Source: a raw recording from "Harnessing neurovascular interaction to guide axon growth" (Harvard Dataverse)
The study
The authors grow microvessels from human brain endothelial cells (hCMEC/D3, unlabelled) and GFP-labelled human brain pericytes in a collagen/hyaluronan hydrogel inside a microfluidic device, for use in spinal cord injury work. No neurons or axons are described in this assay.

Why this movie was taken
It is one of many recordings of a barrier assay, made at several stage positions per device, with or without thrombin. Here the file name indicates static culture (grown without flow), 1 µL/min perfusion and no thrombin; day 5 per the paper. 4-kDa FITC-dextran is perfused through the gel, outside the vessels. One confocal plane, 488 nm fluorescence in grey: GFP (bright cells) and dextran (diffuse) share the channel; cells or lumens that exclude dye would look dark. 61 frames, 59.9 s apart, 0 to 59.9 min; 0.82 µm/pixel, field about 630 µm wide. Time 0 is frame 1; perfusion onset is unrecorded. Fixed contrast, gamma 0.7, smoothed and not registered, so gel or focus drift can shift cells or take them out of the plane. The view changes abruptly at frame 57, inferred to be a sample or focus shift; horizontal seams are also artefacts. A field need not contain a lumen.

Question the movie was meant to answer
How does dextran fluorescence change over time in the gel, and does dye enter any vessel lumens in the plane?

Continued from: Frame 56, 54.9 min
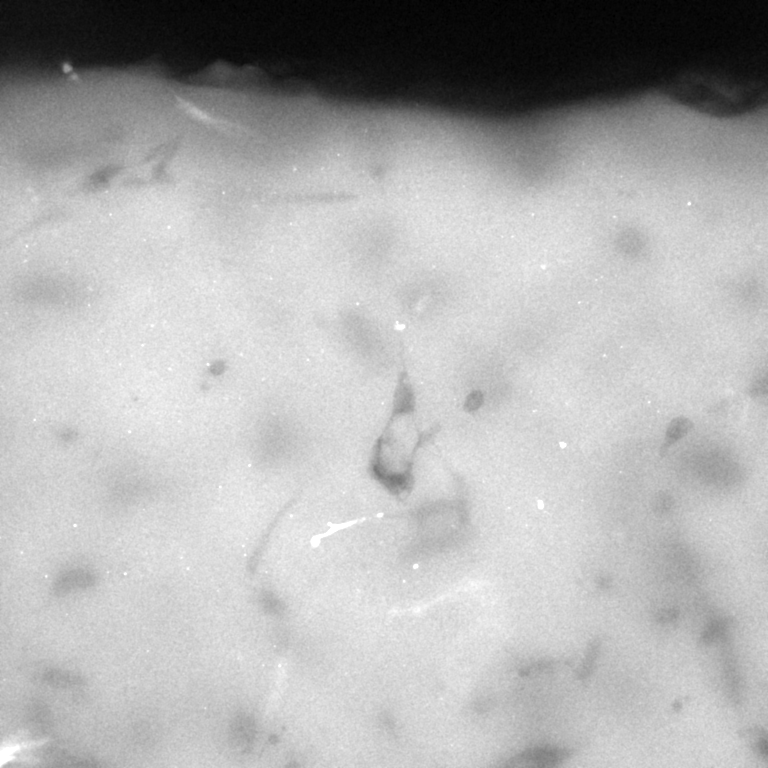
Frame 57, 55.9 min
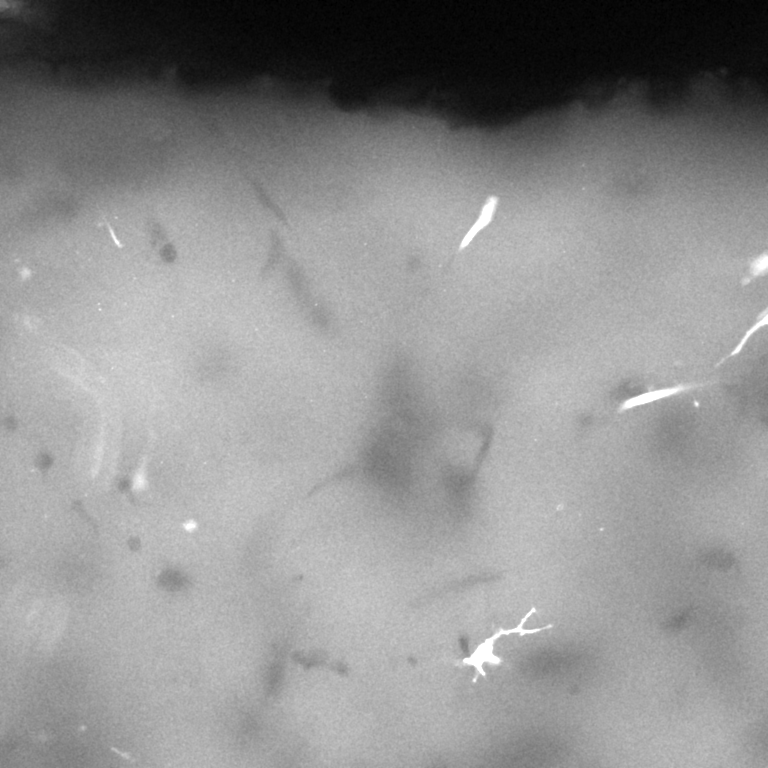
The cells almost certainly did not rearrange within this minute; the plane now probably passes through another depth of the same gel. Another field of the same device changes in the same minute, which points to the stage or device rather than the cells. The gel margin keeps its broad dip, and a blurred shadow lies where the curved body was, as expected if that body is now out of focus. Migration could not replace every in-focus cell so quickly.

This depth holds more in-focus pericytes, so the sparse population described at time 0 reflected one slice. Several are slender spindles, and one is star-shaped with branched processes, a form consistent with cells exploring matrix. One spindle borders a dark, dye-excluding patch, which could be pericyte-endothelial contact or just overlap in depth. Dark cells here also exclude dextran, including a broken, elongated chain toward the upper left that may be linked endothelium, though weakly labelled pericytes would look dark as well.

The gel is about 20% dimmer, but the plane change prevents reading this as dextran loss. Next to the blurred shadow, a thin dark rim curves around a pale space about 35 µm wide and about as bright as the gel. It could be a dye-filled lumen or gel cupped by a cell, and without this plane's filling history barrier tightness remains untested.

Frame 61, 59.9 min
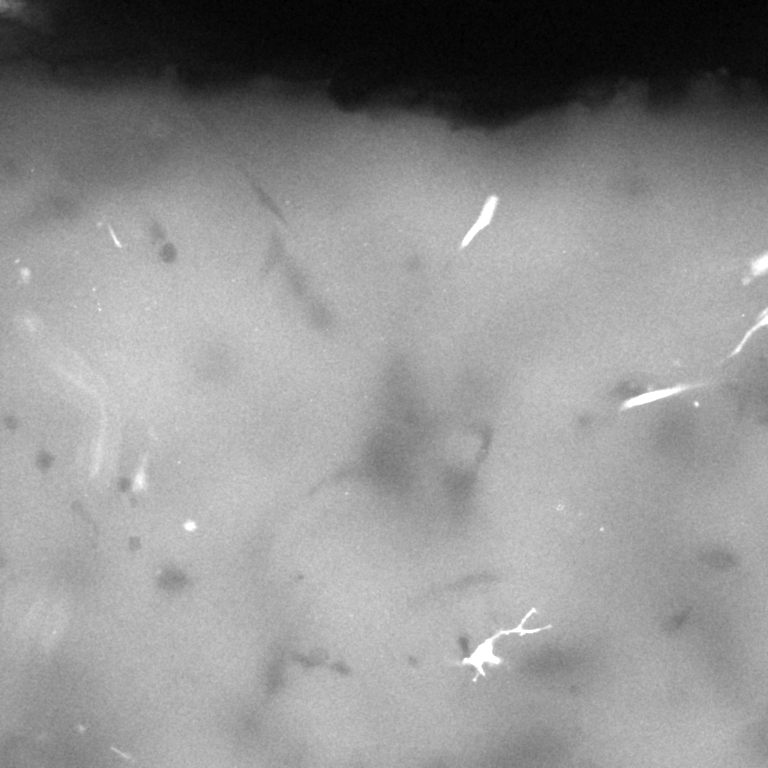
The system is essentially steady at this depth: over four minutes dextran rises by no more than about 1%, consistent with the level gel before the plane changed. The pericytes keep their spindle and branched shapes, and slight fading at a few process tips is more likely slow focus drift or bleaching than retraction. The unlabelled cells still exclude dye, so their membranes remain largely intact after an hour. The dark patch beside one spindle stays next to it, which is compatible with pericyte-endothelial contact but does not prove it.

Next to the blurred shadow of the curved body, the thin dark rim and its pale space about 35 µm wide hold their form and brightness across all four minutes, with the space about as bright as the gel. This could be a dye-filled lumen or gel cupped by a cell; a steady level in a steady gel cannot tell them apart. Across the hour, the gel loaded quickly, crept upward and then levelled off near 42 min, but no sealed lumen could be followed as it stayed dark or filled late, so this field leaves barrier tightness unmeasured.

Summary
Dextran supplied outside the vessels spreads through the hydrogel, and cells with intact membranes exclude it. GFP marks pericytes, while unlabelled cells show only as dark shapes. Dye arrived sharply between 2 and 3 min, as the gel interior was carried 3-4 µm away from the brighter side while its edge stayed fixed; most of that shift relaxed by 8 min. Perfusion probably pushed fluid and matrix together. The gel loaded fastest until about 5 min, slowed, crept up almost steadily from about 20 min, and levelled off within about a minute near 42 min. Cells excluded dye throughout and otherwise hardly moved.

Dim pericytes turned from brighter to darker than the gel as dextran outshone their GFP. The dark arc left of the brightest pericyte is its slender GFP-positive neighbour, and the thin dark line near the gel edge is another pericyte. Dark shapes therefore cannot all be assigned to endothelium.

At 55.9 min the plane shifted, showing other pericytes and unlabelled cells; dextran then stayed steady until 59.9 min.

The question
The movie answers this partly. Gel fluorescence is clear: near-background at 0 min, strong across the field by 5.0 min, more than doubled again by 29.0 min, a further sixth or so higher by about 42 min, then level. Another field of the same device levelled at the same minute, so a change in supply, or less likely in illumination, explains it better than slow local equilibration. The lower level from 55.9 min belongs to another plane and is not evidence of washout. Signal is uncalibrated, so it gives no permeability value.

Lumen entry is not answered. The upper part of the curved body's pale centre stood at about 96% of gel brightness from the moment dye arrived. The lower part rose from about three-quarters to 86% of it between 5 and 21 min, then stayed constant. Slow entry could do that, but its dark rim thinned over the same period, so a changing focal section is at least as likely. The pale space seen from 55.9 min has no filling history. No confirmed lumen stayed dark or filled late. One frame a minute is also coarse: the 4-kDa permeability of well-sealed hCMEC/D3 monolayers, about 0.0007 cm/min (PMC3623852), would let a sealed 30-µm tube largely fill in a few minutes.

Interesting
First, three dim pericytes and one fine process changed from bright to dark, the gel-edge cell by about 6-8 min, the lower-right cell near 10 min, and the slender neighbour and the process near 20 min. For the three cells, contrast fell almost in proportion to gel brightness, at unchanged positions. This would mean GFP and exclusion together can misidentify pericytes as endothelium. Confidence is high, with some early bleaching probable. Separate-colour dextran, or GFP imaging before dye arrives, would test it.

Second, the brightest pericyte's dim right-hand process points to the dark patch, and by 29 min a thin dark line replaces it and continues there. It may be a pericyte touching endothelium, and part of the patch's edge may be pericyte. Confidence is low to moderate, since depth overlap is possible. Z-stacks with CD31 and a pericyte marker would test it.

Third, the curved body keeps a dark rim around a centre whose upper part tracks the gel without lag. It could be an incompletely closed tube or a cell wrapped around matrix. Confidence that it is not a sealed, dye-free space is moderate. A z-stack taken every few seconds during filling, with ZO-1 and collagen staining afterwards, would separate these.

